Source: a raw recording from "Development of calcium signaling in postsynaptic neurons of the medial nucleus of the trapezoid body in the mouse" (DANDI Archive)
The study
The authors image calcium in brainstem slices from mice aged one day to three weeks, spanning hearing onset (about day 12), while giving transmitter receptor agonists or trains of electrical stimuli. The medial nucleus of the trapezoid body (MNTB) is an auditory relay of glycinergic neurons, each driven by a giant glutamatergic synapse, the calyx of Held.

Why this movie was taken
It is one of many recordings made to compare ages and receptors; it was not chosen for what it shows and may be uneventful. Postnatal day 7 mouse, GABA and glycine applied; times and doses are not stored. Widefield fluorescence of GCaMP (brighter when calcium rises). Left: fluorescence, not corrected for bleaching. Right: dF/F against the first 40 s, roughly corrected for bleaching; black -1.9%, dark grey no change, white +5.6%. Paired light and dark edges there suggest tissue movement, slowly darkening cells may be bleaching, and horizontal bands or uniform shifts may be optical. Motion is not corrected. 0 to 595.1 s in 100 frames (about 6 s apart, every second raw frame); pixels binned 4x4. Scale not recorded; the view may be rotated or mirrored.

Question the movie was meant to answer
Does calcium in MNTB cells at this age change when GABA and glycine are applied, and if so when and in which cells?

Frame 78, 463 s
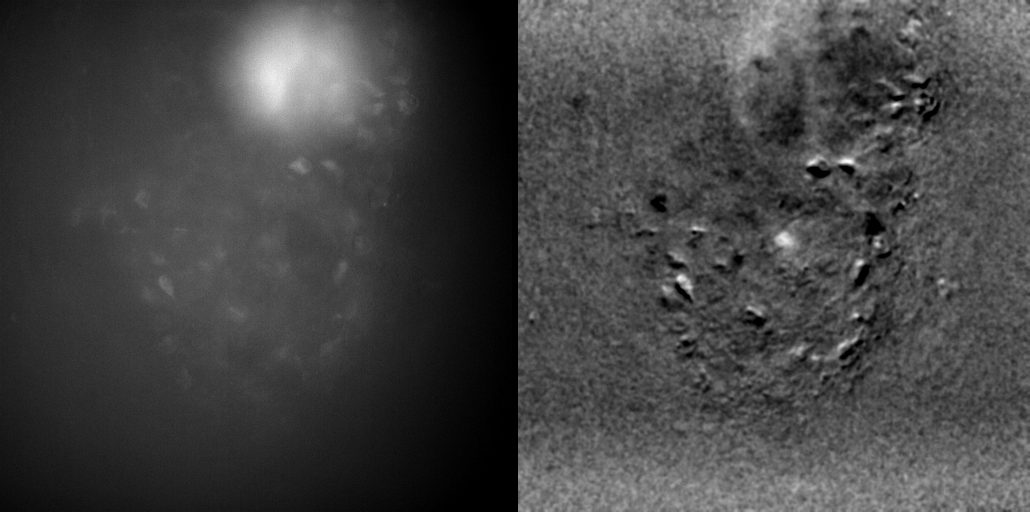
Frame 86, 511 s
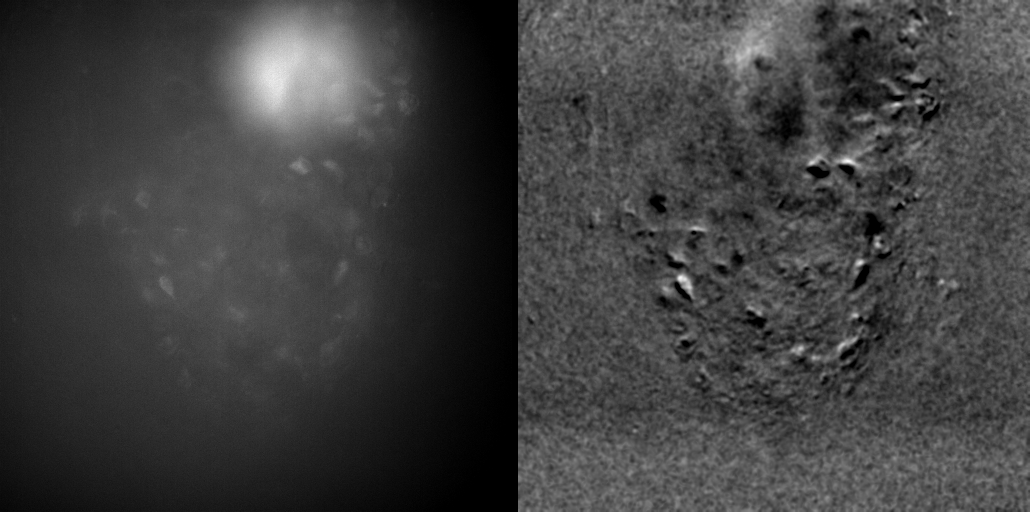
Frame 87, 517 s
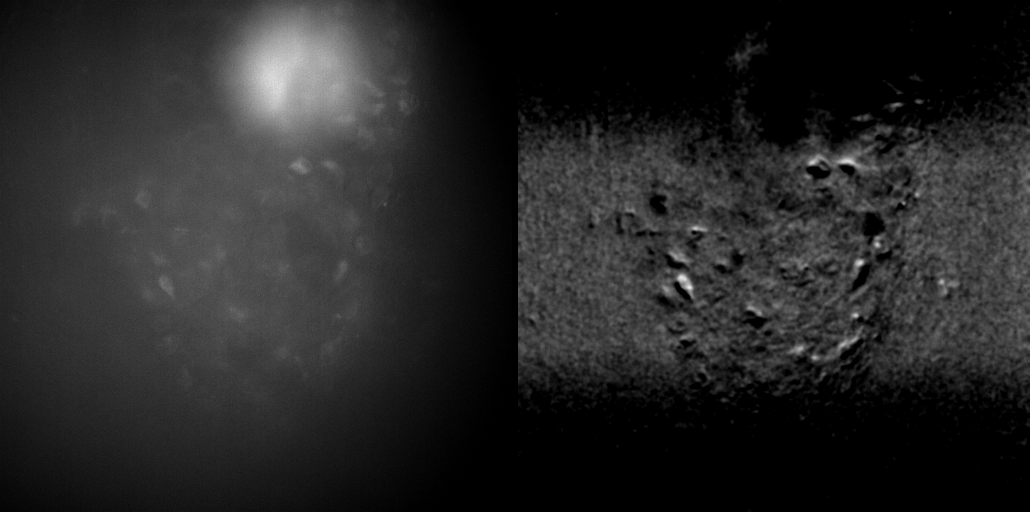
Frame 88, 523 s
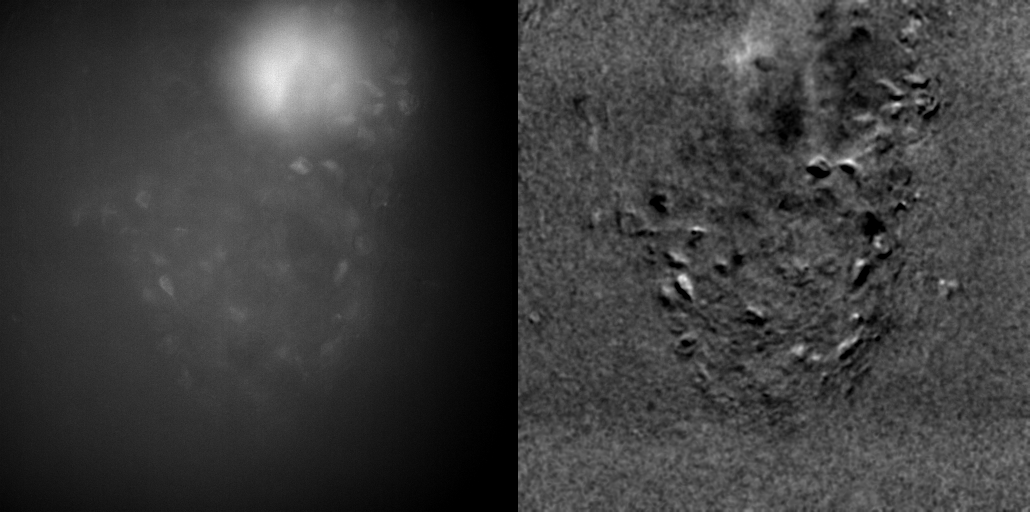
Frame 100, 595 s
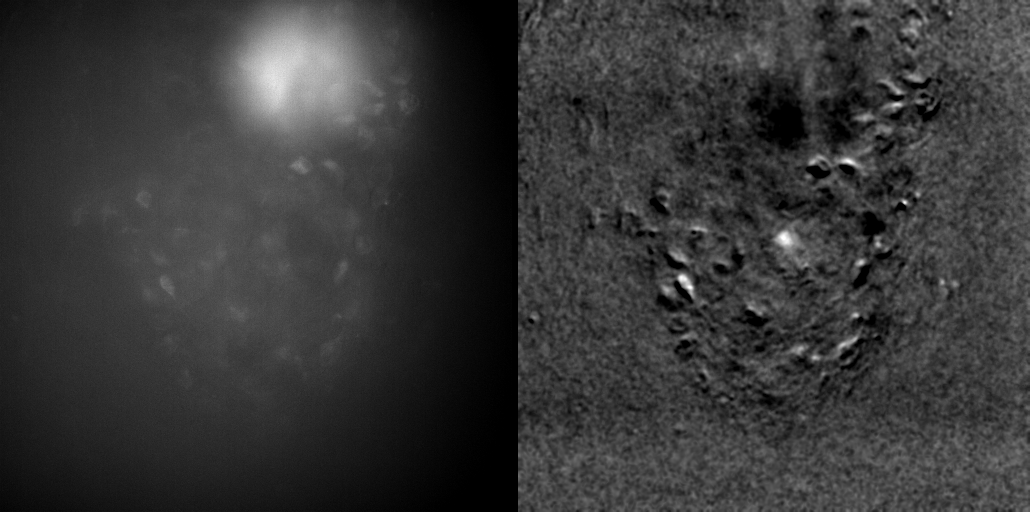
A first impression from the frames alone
One cell repeats a step, slow climb and abrupt end. Seen: absent at 391 s, on at 397 s, climbing to about 4% by 481 s, mostly lost by 487 s, absent through 577 s, then on again at 583 s in the same place. It has no dark partner, and the paired edges on the two bright cells below the patch barely change. Known: slow spontaneous calcium events lasting up to about 200 s occur in both neurons and astrocytes of striatal slices (PMC3893197). Inference: a two-state process, such as a plateau depolarization or regenerative store release, in one cell. It may be a developmental spontaneous event or a single-cell agonist response. The sudden end suggests active termination rather than slow washout.

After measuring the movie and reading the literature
One brainstem cell switches calcium on twice
In a brainstem slice from a week-old mouse given GABA and glycine, one small cell turned its calcium signal on within about 6 seconds, let it climb for about 90 seconds, turned it off and then on again, while nearly all of its neighbours showed no such step.

Three tests that would settle the cause could not be run: an agonist-free recording, drug times, and blockers or voltage. A second P7 slice was not on offer either. What follows is therefore one clean cell in one movie.

Most MNTB cells should be quiet at this age when GABA and glycine are applied; the source paper found no response at P7, and that holds for nearly all cells here: 1 of 53 brighter soma-like sites had a lasting step above 1%. One dim site behaved differently. Its signal jumped by 2.7% between frames at 391 and 397 s, stayed level, climbed to 4.3% by 481 s, fell by 3.0% in one interval, was back to rest by about 505 s, and jumped again by 4.1% at 583 s. Noise per frame is 0.13%. The spot is round, has no dark partner, stays in place, appears in the uncorrected fluorescence, and follows neither image shifts nor field brightness; other cells' mean does not move. Its slow level does correlate with vertical drift (0.41), but drift is gradual and the steps are not. Binning and frame-skipping cannot make such steps, though they may hide faster structure.

Seen: a reversible step, twice. Inferred: calcium in a single cell that enters and leaves a high state by itself. The abrupt end and the return 96 s later make passive drug washout unlikely, as the first reader said. Untested: whether the state is electrical (plateau, tonic firing) or store release, and what the cell is. The amplitude is graded, so 'two-state' is a simplification.

Is the drug needed? I cannot tell. A weak 0.5% rise at 12-66 s at the same site (0 of 226 other sites match) argues for spontaneous switching. But both clear events are late, and in the P2 movie richest in steps only 2 of 55 detected steps precede 120 s, both movement-like; compact ones start at 168-174 s. That fits drug arrival, or a deteriorating slice. Two further switching sites in the P7 movie lie on the bright blob and may be focus effects.

The exact pattern repeats in 0 of 5 other movies; abrupt single-site steps occur clearly in one P2 movie and weakly in another, and not convincingly in three, where injected plateaus would have been seen.

The passages read of the paper do not describe this, and averaging 8-12 cells would hide it. The nearest opened work reports spontaneous calcium transients up to 200 s in striatal slices, store-dependent and partly synchronous (PMC3893197). What is left as new is the nucleus and the squarer shape, from one cell: a modest lead, best tested at full raw rate without agonist.

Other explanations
1. Store release (mGluR/IP3), as in striatum. Group I mGluR calcium signals exist in MNTB at P7. Against: squarer shape, though 6 s sampling hides the true rise. About 25%.
2. Drug-triggered or drug-permitted event in a rare responsive cell. For: timing above, especially a check. Against: the paper reports no P7 response; the cell switches off and returns, so the drug could permit but hardly shapes it. About 35% as permissive factor, about 10% as a plain agonist response. Overlaps with the best explanation.
3. Injury or late deterioration (PMC11232372). For: dim cell, late timing, P2 cells that stay up. Against: complete recovery between events. About 15% for P7; higher for P2.
4. Non-neuronal cell, or a neuron of another type. Not excluded; expression in glycinergic cells is the paper's statement. About 10%.
5. Focus, motion, debris, illumination or display. Measured; below 3% for the main site; perhaps 40% for the blob-edge sites.

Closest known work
Nearest opened: PMC3893197 (passages). Same: spontaneous, repeated calcium transients in slice, up to ~200 s, 5% of putative-neuron events over a minute. Differs: striatum, Fura-2, multicellular synchrony, store/mGluR5 mechanism shown. Left as new here: the site (MNTB, P7) and the squarer shape in one cell.
PMC13679670 (opened): same preparation and drugs; reports no P7 response.
PMC11452489 (opened, passages): plateau depolarizations behind GCaMP6f/OGB1 transients in culture; mean half-width 0.36 s, far shorter.
PMC11232372 (opened, passages): trauma-induced calcium-loaded neurons in neonatal slices; a rival for cells that stay up.
PMC3416767, PMC3403326, PMC13441080: not opened, search abstracts only; bistable neurons or models elsewhere.
PMC10330868: tried, not in the open collection.

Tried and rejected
Motion/focus; illumination jump: brightness recovers at 379-385 s, two frames before the 397 s step, and the later steps have no jump; display or bleaching correction (signal in unnormalised panel); population response (other cells flat). The clip keeps every second raw frame and bins pixels 4x4: binning cannot create a step, frames are picked rather than averaged per the caption, but omitted frames mean brief dips or faster structure inside the 'plateau' could be missed. Widefield gives no optical sectioning, so an overlying out-of-focus cell is possible. The first 40 s serve as dF/F reference and include the weak early rise; this offsets the trace by <1% and cannot make the late steps.
My first draft's claim of drug-independent switching (65%) was lowered after a check. The two blob-edge sites were downgraded. Other3 y142,x190 rejected. Rec_16244101 steps at 144-150 s are simultaneous at many sites and dipolar, rec_16244099 steps at 240 s simultaneous: not counted. Searches without a match: checks.

